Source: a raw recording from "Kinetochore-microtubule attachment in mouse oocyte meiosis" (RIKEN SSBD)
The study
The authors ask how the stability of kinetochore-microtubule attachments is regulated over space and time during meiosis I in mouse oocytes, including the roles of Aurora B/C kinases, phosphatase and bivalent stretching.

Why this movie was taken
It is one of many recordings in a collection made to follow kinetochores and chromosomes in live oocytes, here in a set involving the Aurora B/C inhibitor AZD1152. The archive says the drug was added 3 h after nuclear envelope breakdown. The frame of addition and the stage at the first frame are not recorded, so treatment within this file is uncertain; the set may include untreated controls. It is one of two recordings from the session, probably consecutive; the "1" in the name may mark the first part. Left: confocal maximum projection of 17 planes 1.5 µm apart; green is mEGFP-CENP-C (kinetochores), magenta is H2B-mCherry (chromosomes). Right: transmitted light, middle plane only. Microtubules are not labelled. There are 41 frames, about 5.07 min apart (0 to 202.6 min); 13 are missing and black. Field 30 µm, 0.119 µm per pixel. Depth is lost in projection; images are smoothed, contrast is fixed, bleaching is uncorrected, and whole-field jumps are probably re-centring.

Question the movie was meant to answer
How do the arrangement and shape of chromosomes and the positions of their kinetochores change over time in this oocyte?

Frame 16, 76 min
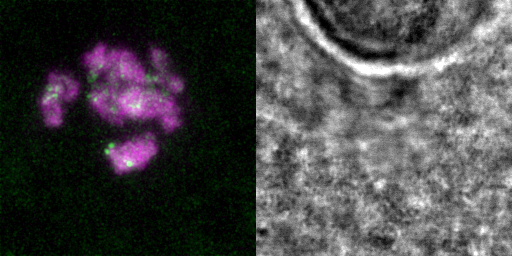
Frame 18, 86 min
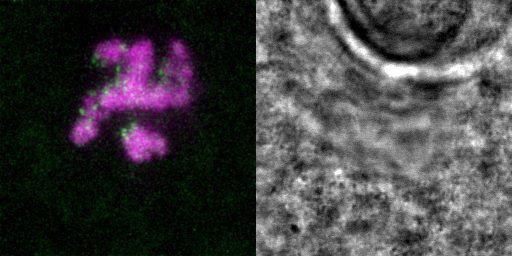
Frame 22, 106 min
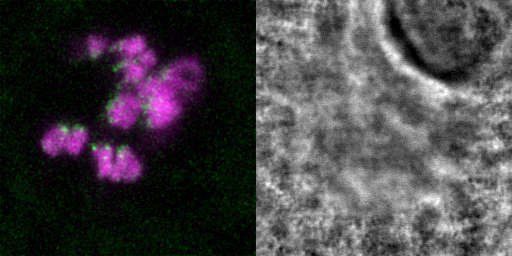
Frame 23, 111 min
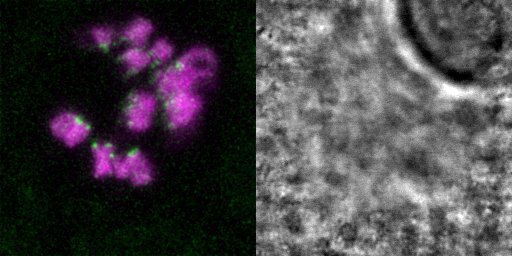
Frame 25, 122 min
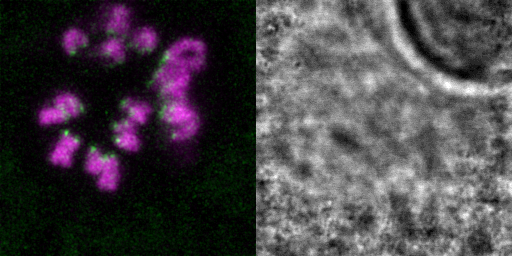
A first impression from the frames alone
Kinetochores polarise inward while chromosomes are still fused in clumps. Seen: by 81-91 min CENP-C spots gather on the edge of the lower clump nearest the main mass and along one face of that mass, before separate bodies can be told apart. The same inward bias persists as the clumps split from 106 to 122 min, and the granule-poor zone visibly broadens only by 106 min. Established: in mouse oocytes chromosomes lie on the surface of an early spherical microtubule mass. Inference: early contact with microtubules may orient centromeres within collective clumps, so that arms are sorted outward as bivalents come apart. Clump rotation is an alternative.

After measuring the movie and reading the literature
Kinetochores face a shared hollow before clumps separate
In one mouse egg cell, the chromosomes' attachment sites (kinetochores) came to face a shared gap while the chromosomes were still stuck together in clumps, and in two of three side clumps they had faced outward 15 to 30 minutes earlier.

The tests that the causal claim needs, a microtubule marker, nocodazole and 3D stacks, cannot be run on these files. The per-clump test could be run, and it came out partly against a wide claim: kinetochores began on the outer side in 2 of 3 side clumps of this oocyte and in 0 of 2 clumps tested in the sister oocyte L10.

After prophase a mouse oocyte must turn tangled clumps into twenty bivalents. The first reader proposed that kinetochores point inward while chromosomes are still fused. In this oocyte they do converge on a shared point in 4 of 4 available frames from 76 to 91 min (p=0.005 to 0.02), when H2B still forms two or three connected bodies. There is no convergence at 61 min (p=0.52), before breakdown, or in a later elongated array in another movie. It about doubles by 117-122 min as bodies separate.

The focus is not the centre of all chromatin, where the test is weak (p 0.07-0.23), but the bay enclosed by the main mass, side clump and lower clump. Single clumps are less certain. The lower clump is outward at 51 min (p=0.004) and 61 min (p=0.037), not significant at 76-81 min, and inward at 86-106 min (p 0.006-0.024). The side clump goes from outward at 61 min (p=0.005) to weakly inward at 91 min (p=0.038), is not significant at 106 min, and depends on hand-drawn outlines. The outward state at 61 min disappears at the laxest spot threshold, though green-weighted positions that use no spots agree with it. Spots are 2-8 per clump.

The lower-clump change looks more like spots travelling than like a rigid turn, but two missing frames and condensation leave turning possible. Maximum projection can also create an apparent shift in any one clump.

The granule-poor zone was small at 76-86 min (66-110 um2) and re-expanded from 139 to 311 um2 between 91 and 106 min. Convergence therefore comes before that expansion, with the caution that a dark sphere disturbs the measure.

L10 shows no robust convergence at 35-41 min and strong convergence with mostly separate bodies at 61 min, but the frames between are missing, so it repeats the outcome and not the order.

Microtubules in the bay are the likeliest cause, by inference. The nearest opened paper (PMC4501430) shows that mouse clumps need the apolar microtubule mass to separate in time; kinetochore orientation within clumps is what remains new here. The source paper's full text and the 2011 kinetochore-tracking study could not be opened and may already contain it. This is a modest, real observation in one oocyte.

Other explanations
1. Clump turning or deformation, wholly or partly (about 20%). For: lower-clump mean direction turns about -97 degrees from 61 to 76 min. Against: best H2B registration needs only about -18 degrees, and spot span grows from 1.3 to 5.0 um. But the 61 min span rests on 2 spots, the clump shrinks 29.5 to 22.3 um2, registration peaks are broad, frames 14-15 are missing, and from 91 to 106 min registration favours a turn of -114. Not excluded.

2. Condensation and release of centromeres from the old envelope, no microtubules needed (about 15%). For: two clumps start with kinetochores at the outer edge while chromatin condenses. Against: does not by itself predict a shared focus; and 3 of 5 early clumps were not outward.

3. Actin (about 5%). For: actin cables touch kinetochores in pig (PMC10014578). Against: that paper says mouse does not form such a cluster; no actin label.

4. Projection, segmentation or bleed-through (about 10%). Maximum projection can move a spot on the top or bottom of a clump to any apparent place, and a tilt in depth could mimic the shift in a single clump. Smoothing and fixed contrast can hide weak spots; missing frames hide the path. Against a full artefact: bleed-through subtraction, depth-matched null, negative control frames, and raw green showing the lower-clump spots.

AZD1152 as cause is unlikely: breakdown is around 51-61 min by loss of the nucleolus and condensation, and the drug came 3 h later (inference).

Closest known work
Nearest opened: PMC4501430, mouse oocyte. Chromosomes start clustered around the nucleolus and at the nuclear periphery and separate within an hour of breakdown; timely separation needs the apolar microtubule mass. Same cell, stage and clumps. Left as new: where kinetochores lie within the clumps before separation; not in the passages read.

PMC5832872 (opened): HeLa rosette, lateral attachments on the surface of the nascent spindle. Same geometry in outline; differs in being mitosis with centrosomes and no fused clumps.

PMC10014578 (opened): actin clustering in pig and human; not in mouse.
PMC7253481 (opened), PMC12214816 (opened), PMC4319955 (opened): mouse oocyte kinetochores, early spindle, PLK1; passages read give no orientation in clumps.

Not opened: Kitajima 2011 Cell (kinetochore tracking; the likeliest prior report), Magidson 2011 Cell, and Brunet 1999 (PMC2199729, not in the open collection).

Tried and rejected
A general outward-to-inward reversal, as I first wrote it: rejected after per-clump tests (2 of 3 side clumps here, 0 of 2 in L10). Orientation toward the centre of all chromatin at frames 16-19: weak. An area-weighted null: replaced by a depth-matched one with sisters merged. Rigid turning: disfavoured but not excluded. Transmitted-light zone as a spindle measure: rough only, disturbed by the dark sphere. L3 and L8 as replicates: too late. Tests the mechanism needs but that cannot be run here: microtubule label, nocodazole, 3D stacks.

